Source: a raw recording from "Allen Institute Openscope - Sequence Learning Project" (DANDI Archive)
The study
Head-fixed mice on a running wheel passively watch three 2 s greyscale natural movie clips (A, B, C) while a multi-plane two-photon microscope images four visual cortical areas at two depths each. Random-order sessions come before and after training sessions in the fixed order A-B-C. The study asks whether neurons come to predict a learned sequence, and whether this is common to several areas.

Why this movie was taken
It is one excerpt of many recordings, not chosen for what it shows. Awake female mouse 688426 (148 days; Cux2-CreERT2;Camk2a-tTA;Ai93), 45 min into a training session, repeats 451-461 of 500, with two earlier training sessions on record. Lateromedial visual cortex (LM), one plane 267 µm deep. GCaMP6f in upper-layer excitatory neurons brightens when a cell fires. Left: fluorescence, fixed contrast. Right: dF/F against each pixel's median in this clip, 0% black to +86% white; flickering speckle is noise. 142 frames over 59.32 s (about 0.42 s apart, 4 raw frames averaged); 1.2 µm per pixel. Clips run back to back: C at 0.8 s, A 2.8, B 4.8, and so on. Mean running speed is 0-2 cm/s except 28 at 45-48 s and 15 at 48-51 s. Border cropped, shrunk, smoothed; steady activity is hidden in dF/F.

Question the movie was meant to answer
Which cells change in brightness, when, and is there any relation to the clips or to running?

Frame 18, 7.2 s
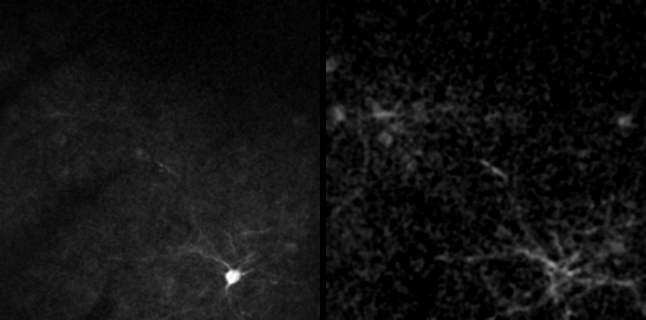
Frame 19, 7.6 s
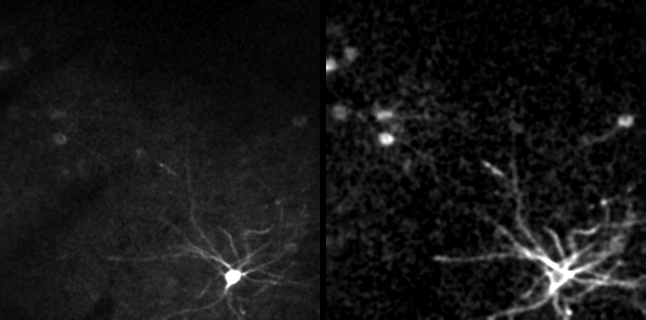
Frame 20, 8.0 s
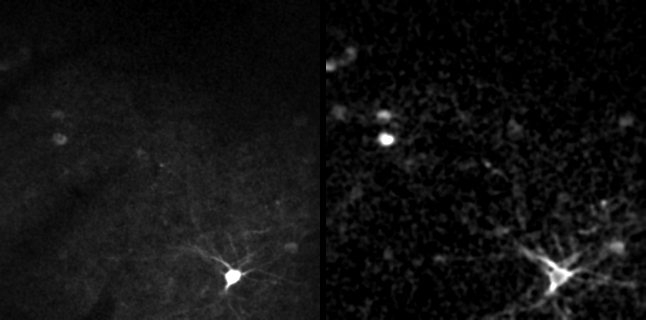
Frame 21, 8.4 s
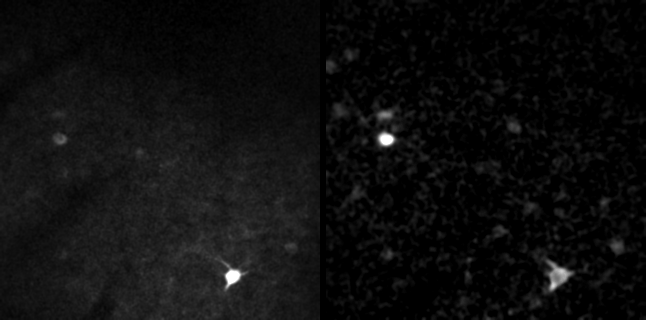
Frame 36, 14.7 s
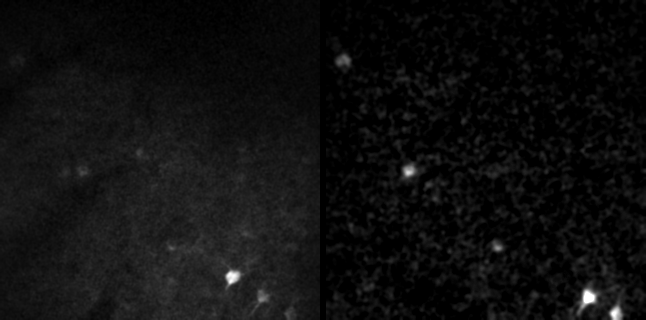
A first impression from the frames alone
A distal segment appears to lead the arbor in burst 1 but not in burst 2. Seen: at 7.2 s the proximal arbor is only faintly raised and the long dendrite barely visible, yet the distal segment is already among the brightest processes. At 41.2 s the proximal arbor is similarly faint and the segment is absent, appearing only at 41.7 s. At 52.2 s it is faint. The brightest bead also differs: toward the outer end in burst 1, nearer the long dendrite in bursts 2 and 3. Known: dendrites can generate local spikes before or independently of somatic firing. Inference: burst 1 may have included a local dendritic event at this branch, so similar whole-arbor bursts could start in different ways. Membership in this cell is probable, not proven, and a frame averages 0.42 s.

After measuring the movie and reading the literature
One dendrite piece rises unusually strongly early on
In one of three whole-cell bursts of a mouse visual neuron, a far piece that is probably its dendrite was nearly twice as bright in the starting frame as the rest of the cell predicts, but the cell body was already rising, so the piece cannot be said to lead.

Said first: the test that the claim needs, ordering soma and branch in unaveraged frames, cannot be run here. The effect is seen in 1 of 3 bursts of one cell, and neither of two other movies could test it.

The brightest LM neuron lights its whole arbor three times in this minute. The first reader saw a detached beaded piece, about 30 µm long, bright at 7.2 s (frame 18) while the arbor was faint, but not at the similar moment at 41.2 s (frame 99). The pixels bear this out. The piece reaches 65% of its peak in frame 18, 16% in frame 99 and 47% in frame 125; its sister, the upper long dendrite, reaches 19, 28 and 42%. On a common scale the piece is at 0.72 and the arbor at 0.39 in frame 18, and equal in frame 125. It rises in all three arbor bursts and at no other time, so it is probably this cell's, though no continuous link was traced.

The word 'lead' does not survive. In frame 18 the soma rim already has about a third of its peak rise, and at frame 17 neither piece nor arbor is raised. Pooling four raw frames over 0.42 s hides the order within that window and could by itself turn differences in gain or decay into an apparent lead. What remains is a relative excess in the first frame of one burst.

That excess is only moderately secure. The plainer look-elsewhere test gives p 0.074, and overall heterogeneity in burst 1 gives p 0.12. Predicting burst 1 from each branch's behaviour in the other two is stronger, family-wise p 0.015, but that test is optimistic. The contrast between bursts 1 and 2 holds in 6 of 6 background and width choices, though the piece never ranks first of 26 in onset fraction. Other distal pieces are also early in burst 1, and another changes as much between bursts. Lateral movement is negligible. A small focus change is not excluded: the sister looks different in burst 1, and my focus measure is insensitive. The outer bead is partly a spot visible at rest.

The likeliest account is a global burst whose calcium is uneven across branches, caught mid-rise. Extra local calcium in this branch is possible, but its cause is untested. The nearest opened paper, in motor cortex, found most dendritic events coincident with global ones and left local modulation within them open (PMC6821494); sister branches differ in spike-evoked calcium in slices (PMC8979587), and branch-specific events in V1 layer 5 tufts are rare and small (PMC6974354). The record reports nothing on dendrites, and no paper of the dataset was found. New here is one unreplicated example.

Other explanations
1. Extra local synaptic or regenerative calcium in this branch within the burst's first frame: about 0.22. For: burst-specific excess with the sister low; segment/sister sum ratio 3.27 in burst 1, 1.35 and 1.89 in bursts 2 and 3. Against: 1 of 3 bursts, p 0.074 in the plainer test, other distant pieces vary too, membership unproven, no voltage or input was measured.

2. Small focus change or local tissue movement: about 0.13. For: the sister is dimmer and looks straighter at its upper end in burst 1, and spot (162,170) is up at frame 18 (2632, median 2200); several pieces deviate together in burst 1. Against: in-plane shifts <=0.1 px; the segment's line position stays within about 0.3 px wherever it is bright enough to fit. Static correlation at frame 18 is not low (0.654), but a simulated blur of 1 px lowers it only from 0.634 to 0.608 against a frame-to-frame SD of 0.011, and lateral blur is not real defocus, so a small depth change is not excluded.

3. Segment belongs wholly or partly to another cell: about 0.10. For: gap of about 10 px from the long dendrite; many other cells fire at 7.2-8.4 s. Against: it rises in 3 of 3 arbor bursts and at no other time; its hooked inner end points to the long dendrite.

Scan order: not a main cause (inference): the delay across the field is at most one plane frame in a 4-frame average, and the sister at the same height is dim.

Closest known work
Nearest, PMC6821494 (Kerlin 2019; opened): layer 2/3 and L5 dendrites in awake mouse motor cortex, soma imaged together with dendrite at 15 Hz. Most dendritic transients coincide with global events; independent ones are rare in L2/3, skewed to a few segments, and often outlast the global event; local modulation of amplitude during global events is explicitly left open. Same: a distal segment modulated within a global event. What is left as new: only a single example in LM during a movie clip, with the excess at the onset, unreplicated.

PMC6974354 (Francioni 2019; opened): V1 layer 5; about 3% of tuft transients branch-specific, limited to the smallest amplitudes. Differs: layer and compartment.

PMC8979587 (opened): layer 2/3 in slice; sister branches differ in spike-evoked calcium influx, and weak branches need added synaptic input. Differs: shown as a branch property, whereas here the contrast changes between bursts.

PMC10244179 and PMC6664352: search openings only, not opened.

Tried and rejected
Not runnable here: unaveraged frames to order soma and branch, a z-stack to trace the piece, other bursts of the session. Lateral drift: <=0.1 px, rejected. Distance from soma: no correlation with onset fraction (rho 0.14, 0.06, -0.05). Peak size: rho 0.09, -0.11, 0.13. Control lines off the arbor: nothing at the bursts. Display scaling: values converted back from gamma; only the soma centre saturates. Background choice: contrast between bursts 1 and 2 persists in 6 of 6 choices, smallest 0.53 v 0.23. Depth change: static correlation is only weakly sensitive even to simulated blur, so its null does not count. Burst-to-burst comparison in rec_16015388: errors of about 0.1-0.2 on each fraction, too noisy.

